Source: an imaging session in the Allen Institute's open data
# Inhibitory neurons in the visual cortex of a mouse that could not wait

This mouse was supposed to lick when a flashing picture changed. For more than half an hour it licked about every three seconds instead, and each early lick postponed the change. One picture stayed on for 282 flashes in a row, three and a half minutes.

That impatience exposed three properties of the inhibitory neurons in its primary visual cortex. Nearly all of them surged with small movements, on average by about twice as much as they responded to a repeated picture. Beneath the surges they held a pattern specific to the picture on the screen, and minutes of repetition barely weakened it. And when the picture did change, their response grew with how long the new picture had been away, at least in the first 40 minutes, while the length of the old picture's stay made little difference.

## The circuit and the session

Inhibitory neurons limit when and how strongly the excitatory cells of the cortex fire. Other work divides them into a few families. Parvalbumin cells inhibit cell bodies, and somatostatin cells inhibit dendrites. VIP cells mainly inhibit other inhibitory cells. Layer 1, just under the surface, has inhibitory cells of its own that receive long-range input.

In this male mouse, almost five months old, the calcium indicator jGCaMP8s was targeted to all of these families together, so no cell's family is known. The recording followed 437 cell bodies for an hour, about 11 times a second. They lay in eight planes, each 400 µm wide, from 34 to 324 µm deep: layer 1 to roughly the top of layer 4. Activity is given as ΔF/F, the percentage by which fluorescence exceeds its baseline, and differences in ΔF/F are given in points. A flash response is the rise from flash onset to 0.15–0.35 s later.

The mouse stood head-fixed on a wheel, at the training stage that introduces natural photographs. One of eight pictures appeared for 250 ms, then grey for 500 ms, over and over. A lick just after a change earned water. Early licks aborted 973 of 1,128 trials, so the hour held only 135 changes, seven of them with free water. The mouse was not merely guessing: it licked after 46% of the other changes, against 21% of repeats that followed a similar pause in licking. It ran for 11% of the first 36 minutes and 45% of the remainder, when it also missed most changes.

## 1. Small movements recruit almost every inhibitory cell

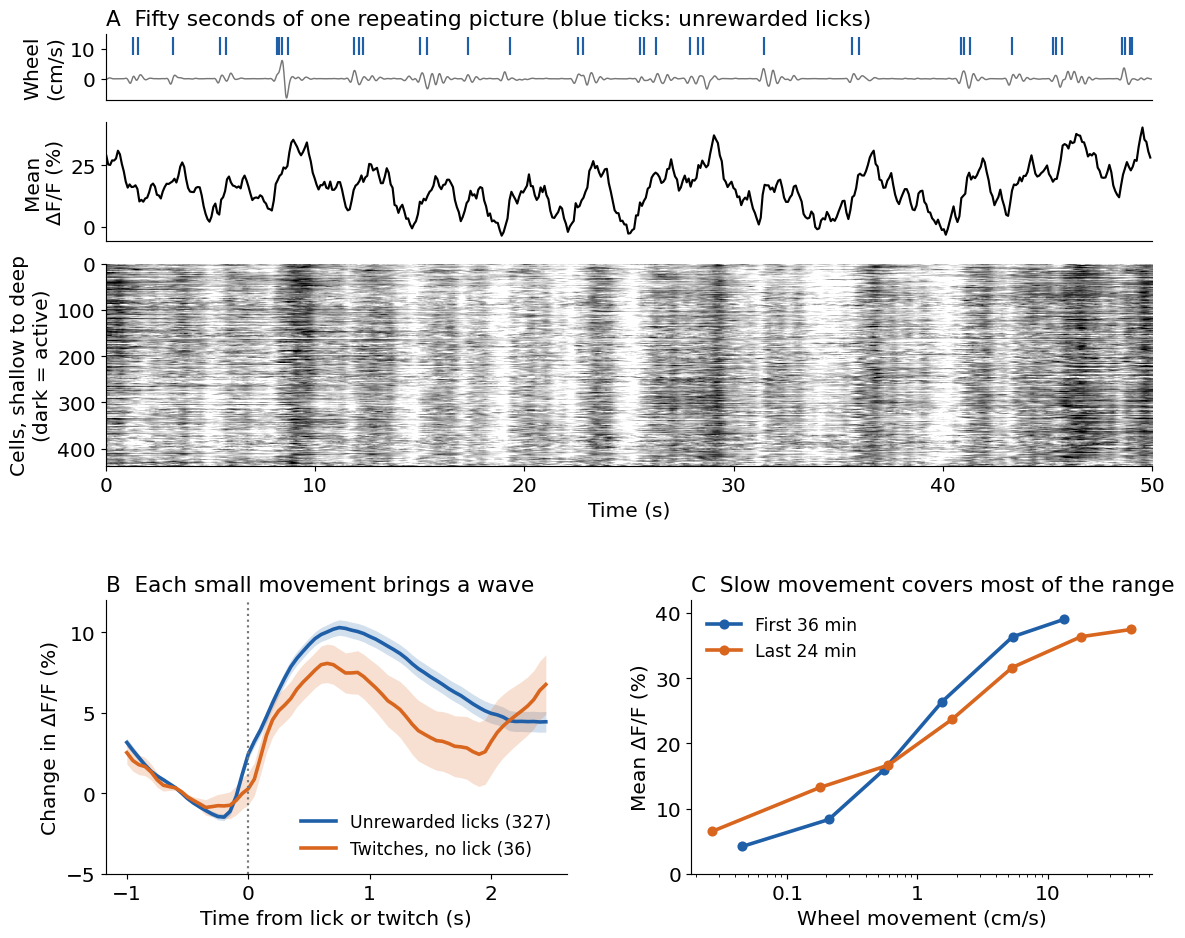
While the mouse stood and licked, the cells rose and fell together through the whole depth of the recording (panel A). Across 327 isolated, unrewarded bouts of licking, mean activity climbed by 10 points from the preceding lull and peaked 0.75 s after the first lick (panel B). When the mouse stayed still after a similar lull, activity kept falling. A repeated picture raised it by about 5 points. In 97% of cells the average rise was larger than at randomly shifted times, and no cell showed a reliable fall. On a typical single bout, about three quarters of the cells rose.

The wave did not need a lick. Licks came with a jiggle of the wheel, typically about a centimetre back and forth, and 36 similar twitches without licking raised activity by 7 points. Cells that rose most for licks also rose most for twitches (correlation 0.76). Water added little at first: rewarded licks gave 12 points, including the response to the changed picture. Activity then stayed high for seconds while the mouse drank.

Small movements covered most of the cells' range (panel C). Mean ΔF/F was 6% when the wheel was still, 26% when it moved at 1–3 cm/s, 34% at 3–10 cm/s and 38% above 30 cm/s. Movement predicted 66% of the variation in the population average in held-out stretches of the session, and the pictures predicted 2%. For the median single cell the figures were 29% and 6%.

Licking probably also shook the brain, leaving a separate signature. At the instant of the lick some cells brightened briefly and others dimmed, partly matching the way each changed as the focus drifted over the hour (correlation about 0.4). The slower wave bore no such relation to focus. The surrounding mesh of inhibitory fibres carried the wave almost as strongly, but 94% of cells still rose with that background fully subtracted.

Running is known to raise activity in parvalbumin, somatostatin and VIP cells during visual stimulation (Pakan et al., 2016, eLife). Fidgets have been reported to excite about 26% of excitatory cells in visual cortex and suppress 21% (Ramadan et al., 2022, eNeuro), though by criteria different from those used here. The likely driver is the arousal that accompanies movement, since cortical axons releasing acetylcholine and noradrenaline follow both whisking and locomotion (Collins et al., 2023, eLife). Without pupil measurements, arousal and movement cannot be separated in this mouse.

## 2. The picture's pattern survives minutes of repetition

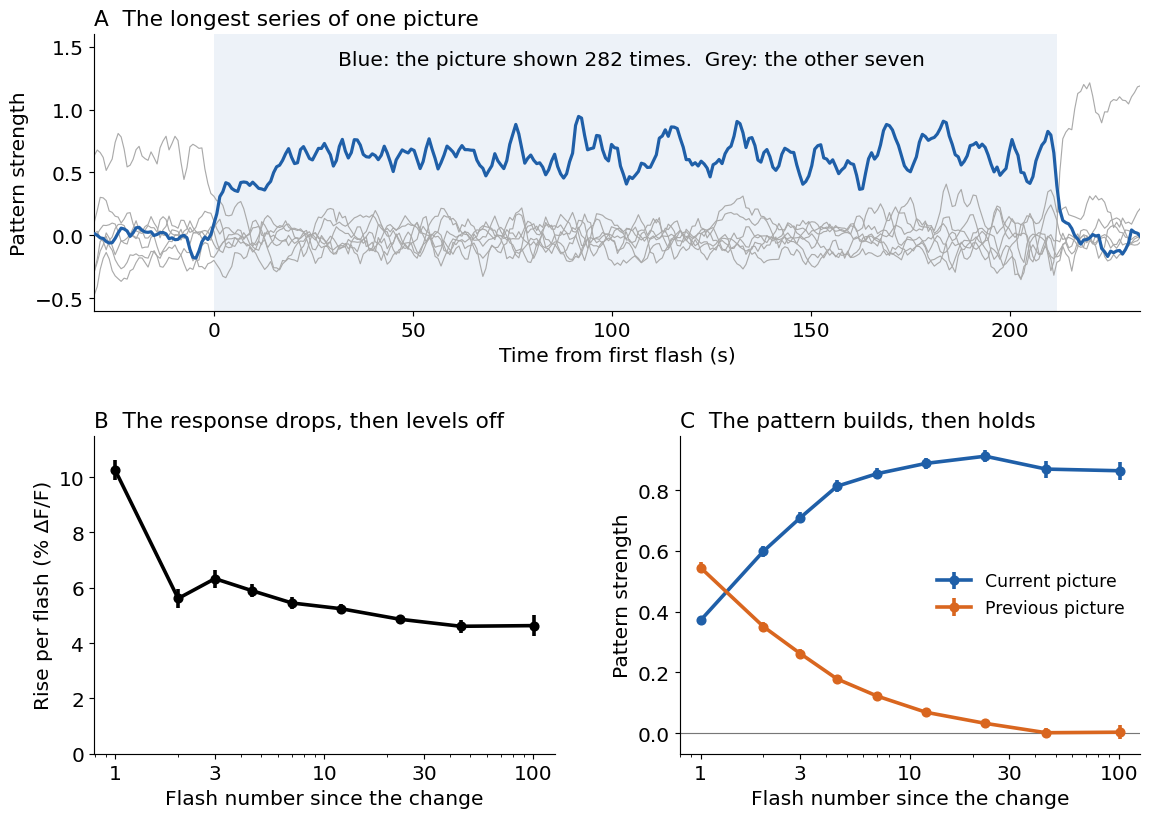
Flashes reliably excited 82% of the cells, and 71% responded differently to different pictures. Their preferences were broad: a typical responsive cell gave at least half its best response to five or six of the eight. Together, however, they were precise. From the fourth flash of a series onward, the standing pattern of activity across cells, which includes calcium left by recent flashes, identified the picture on 99% of held-out flashes, where guessing would give 12.5%. It did so equally well in stillness and in running.

Adaptation, the weakening of a response with repetition, was mostly over after one flash. The mean response fell from 10.3 points on the first flash to about 6 on the second and third, a drop exaggerated by calcium still decaying from the first. It then slid to 4.6 by about the fortieth and stayed there (panel B).

The pattern lasted as well. Pattern strength in the figure measures how strongly the cells express a picture's signature, as learned from its other appearances. Through the 282-flash series the correct signature stayed above the other seven, without decline (panel A). In the 14 series of at least 80 flashes, its strength after flash 64 was 95% of that at flashes 9–16 (95% confidence interval, 87–105%). The rise on a single flash, ignoring the standing level, identified the picture 79% of the time at the start of a series and 59% after flash 64. In the long series, nearly all of that loss came within the first few flashes.

The outgoing picture lingered (panel C). On the first flash after a change, the standing level still pointed to the old picture 77% of the time, although the fresh rise already pointed to the new one. About five seconds later the old signature retained 14% of its full strength, and after 25 s it was gone. Slow clearance of calcium could produce this tail, so it is not evidence that the cells keep firing as a memory.

The probable source of the steady pattern is an excitatory drive that drops quickly and then reaches a balance between depletion and recovery. Whatever its source, these cells did not stop representing a monotonous picture, and their total response did not build up to suppress it.

## 3. A change doubles the response, even when the mouse misses it

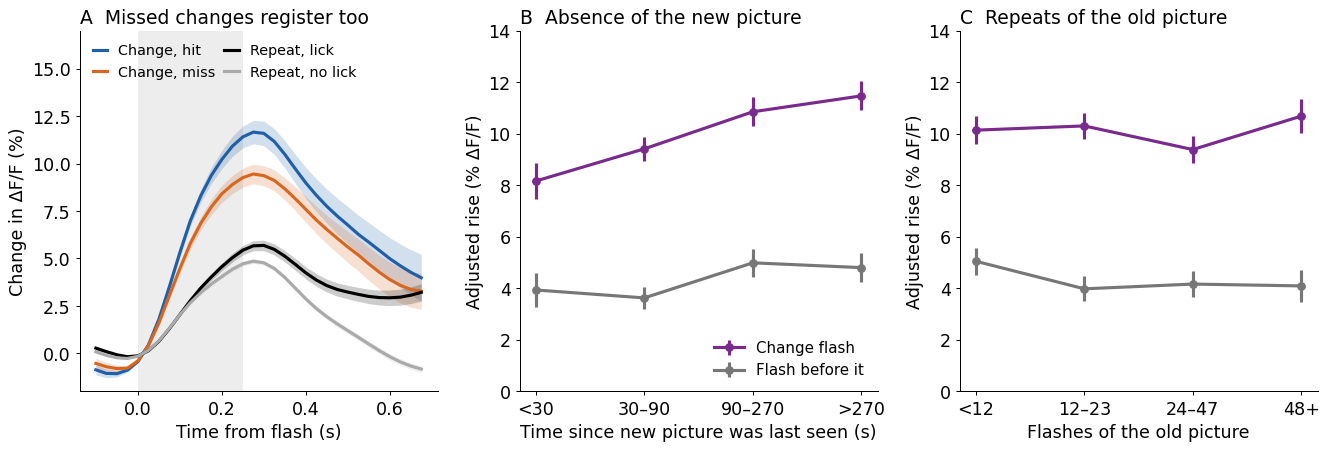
A new picture raised activity by 10.3 points, against 4.7 for repeats that followed a similar pause in licking. The extra response was significant in 261 cells (60%), and only three cells responded significantly less. The ratio lay between about 1.7 and 3 at every depth.

Movement does not account for it (panel A). The extra response was present within 0.2 s, well before the typical lick at 0.43 s. On 26 missed changes during which the wheel hardly moved, the cells rose by 8.0 points, against 3.2 for equally quiet repeats.

Hits did bring a larger rise than misses, 11.3 points against 9.3. But when the mouse was not running, hits also began from a quieter population, at 8% ΔF/F against 16%. Once starting level, movement, picture history and time in the session were allowed for, the difference vanished (0.2 ± 0.7 points, mean and standard error). The cells identified the new picture about equally well on hits and misses, 76% and 80%.

The change therefore reached this circuit on trials that the mouse let pass. The failure probably lay later, in deciding or in caring to respond. The doubling itself is what one would expect if a new picture arrives through inputs that the old picture has not tired.

## 4. A picture that has been away longer tends to evoke more

If the change response signalled a broken expectation, a longer series of the old picture might be expected to enlarge it. At first sight it did, weakly. But long series also kept the other pictures off the screen for longer, and the irregular timing of this session allowed the two influences to be told apart.

Absence was the one that mattered (panels B and C above). With picture identity, movement, starting level, outcome and time in the session held equal, a picture last seen under 30 s earlier evoked 8.2 points. It evoked 9.4 after 30–90 s, 10.9 after 90–270 s and 11.5 after longer gaps. Across 128 returns, each doubling of the absence added 0.7 ± 0.2 points (p < 0.001 against shuffled gaps), and 73% of cells leaned in this direction. By contrast, with absence also held equal, a change after fewer than 12 flashes of the old picture evoked 10.1 points, and a change after 48 or more evoked 10.7. A reward at the previous change made no detectable difference.

The absence effect held on hits and on misses, and with the fibre background fully subtracted. Two results urge caution. The effect came mainly from the first 41 minutes, at 1.1 ± 0.3 points per doubling. In the last 19, which held 73 of the 128 returns and had shorter gaps, it was undetectable (0.2 ± 0.2). The flash just before the change also showed a smaller trend in the same direction, which suggests some contribution from the animal's state, although allowing for that flash left the effect intact. The mouse was no more likely to catch a long-absent picture.

A model of this task explains change detection through synapses that weaken with use and recover with a time constant of 1.5 s (Hu et al., 2021, PLoS Computational Biology). Such synapses would have recovered fully within nearly every gap here. These cells may reflect a second, picture-specific process that fades over minutes, or as other pictures intervene; the session cannot separate the two. It may be related to the stronger responses that visual cortex gives to rarer stimuli (Tring et al., 2023, Nature Communications). My guess is that the inhibitory cells inherit it from slowly recovering excitatory inputs.

## 5. Deep cells favour the picture, and a shallow minority works in counterphase

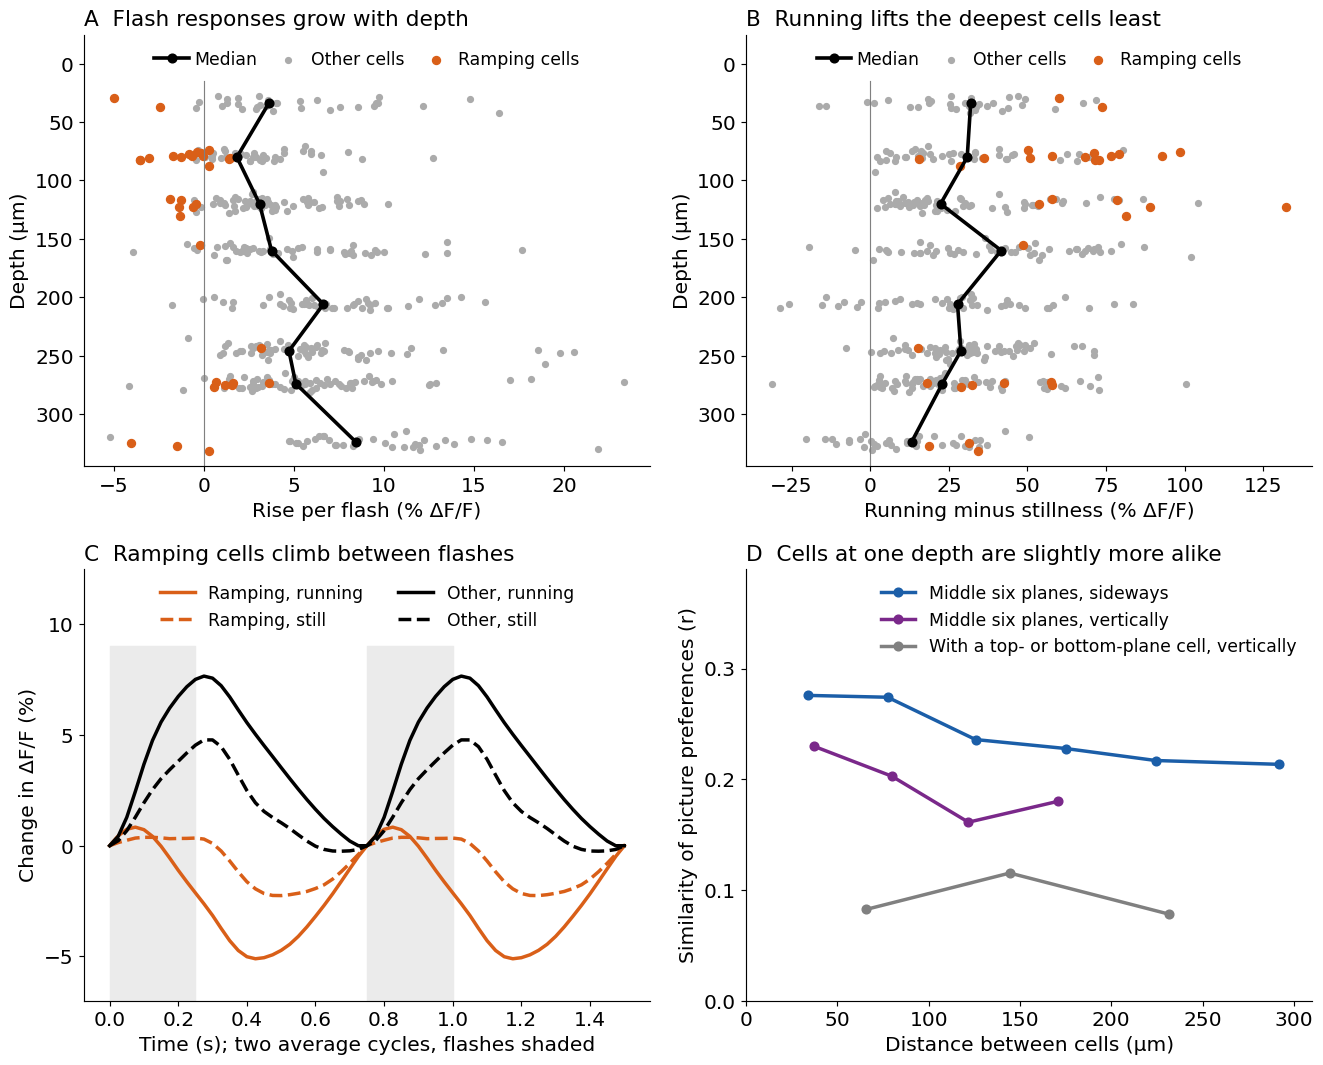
The balance between vision and movement shifted with depth. The median flash response grew from 1.9 points at 80 µm to 8.6 at 324 µm (panel A). Running raised activity in 93% of all cells, but by a median of only 14 points in the deepest plane, against 29 above it (panel B). A simple difference in optical quality would scale both signals in the same direction. The deepest cells probably lie closer to the thalamic input that enters layer 4.

Layer 1 broke the trend. Its cells responded modestly, by 3.7 points, yet sets of 30 identified the picture on 71% of flashes. Equal sets from 80–274 µm managed 42–53%, and those from the deepest plane 65%. Although it rests on one plane of 34 unusually bright cells, this suggests that layer 1 inhibition carries considerable visual detail.

Thirty-three cells (8%) ran against the rest: they dipped after each flash and climbed through the late grey interval toward the next (panel C). A third of them, including most of the deeper ones, first rose slightly with the flash. Ramping cells made up 16% of cells at 80–120 µm and 4% elsewhere. At those shallow depths, running lifted them by a median of 71 points, against 21 for their neighbours. Their rhythm swung by 5.9 points when the mouse ran and 2.6 when it was still, while that of the other cells swung by 7.7 and 5.0. The mouse slowed slightly after each flash, but the ramping cells kept most of their dip on flashes with no slowing. Twenty-three of them, nearly all shallow, ramped even with no background subtracted.

In well-trained mice, VIP cells ramp up between familiar pictures and are suppressed when one appears (Garrett et al., 2020, eLife). Depth, timing and sensitivity to running all make VIP the best guess for the shallow ramping cells. If so, the rhythm is already present in an animal that performs poorly. It need not reflect a learned expectation, because strongly driven cells recovering from each flash's inhibition would behave the same way.

## 6. Cells at one depth are slightly more alike than cells in one column

Picture preferences were only loosely arranged in space (panel D above). In the six middle planes, from 80 to 274 µm, two cells at the same depth and within 100 µm had responses to the eight pictures that correlated at 0.28 on average. The figure was 0.23 at 100–200 µm sideways and 0.21 beyond, a small but reliable decline. Cells roughly above one another were a little less alike at similar distances: 0.22 within 100 µm and 0.17 at 100–200 µm. There was no sign of columns, since cells in different planes were about as alike when offset sideways as when stacked.

The advantage of a shared depth survived full subtraction of the fibre background (0.19 against 0.13 for close pairs). Moment-to-moment fluctuations that neither pictures nor movement explained showed it too, correlating at 0.19 sideways and 0.15 vertically over 100–200 µm. Cells in the top and bottom planes were more individual. Their preferences correlated at only about 0.1 with those of other cells, near or far, even within their own plane.

Parvalbumin cells are known to be broadly tuned, to differ from their neighbours, and to connect most strongly with excitatory cells that respond as they do (Znamenskiy et al., 2024, Neuron). Broad but selective sampling of that kind would give weak local similarity. The small effect of depth may reflect each layer's different inputs and its different mixture of inhibitory families.

## 7. Broad preferences last the hour, but favourites are fragile

The mouse went from standing and licking to bouts of fast running, yet the cells largely kept their preferences. Among selective cells, responses to the eight pictures in the two halves of the session correlated at a median of 0.70. Random splits that ignored time gave 0.71, and pairs of different cells gave 0.18.

Only 39% of these cells kept the same single favourite, against 15% by chance. That looks like drift, but random splits gave just 45%. A broadly tuned cell has several near-ties, and noise decides the winner.

The population pattern shifted only modestly. Signatures from the first half identified 96% of flashes in the second, and the reverse gave 83%. Even signatures from the first 20 minutes identified 88% of flashes in the last 20, for the six pictures shown often enough early on. They failed for the other two, which had appeared in just one series each. The focus drifted by 3–10 µm and behaviour changed greatly over that span, so the remaining loss need not mean that the circuit changed. Stable input connections, read under changing conditions, are the simplest account.

## What this suggests about inhibition

In this one mouse, bodily activity set the overall level of the inhibitory population and lifted some cells far more than others. The picture added a smaller but distinctive pattern across the cells. For much of the session, the rise at a change also carried information about the past several minutes. Excitatory cells were not recorded, and calcium does not measure inhibition delivered, so the consequences are conjecture. One possibility is that inhibition rises to match extra excitation that movement brings to the cortex, while keeping its visual specificity. If so, an impatient learner and a calm expert would view the same pictures under quite different inhibitory conditions, before any synapse had changed with learning.

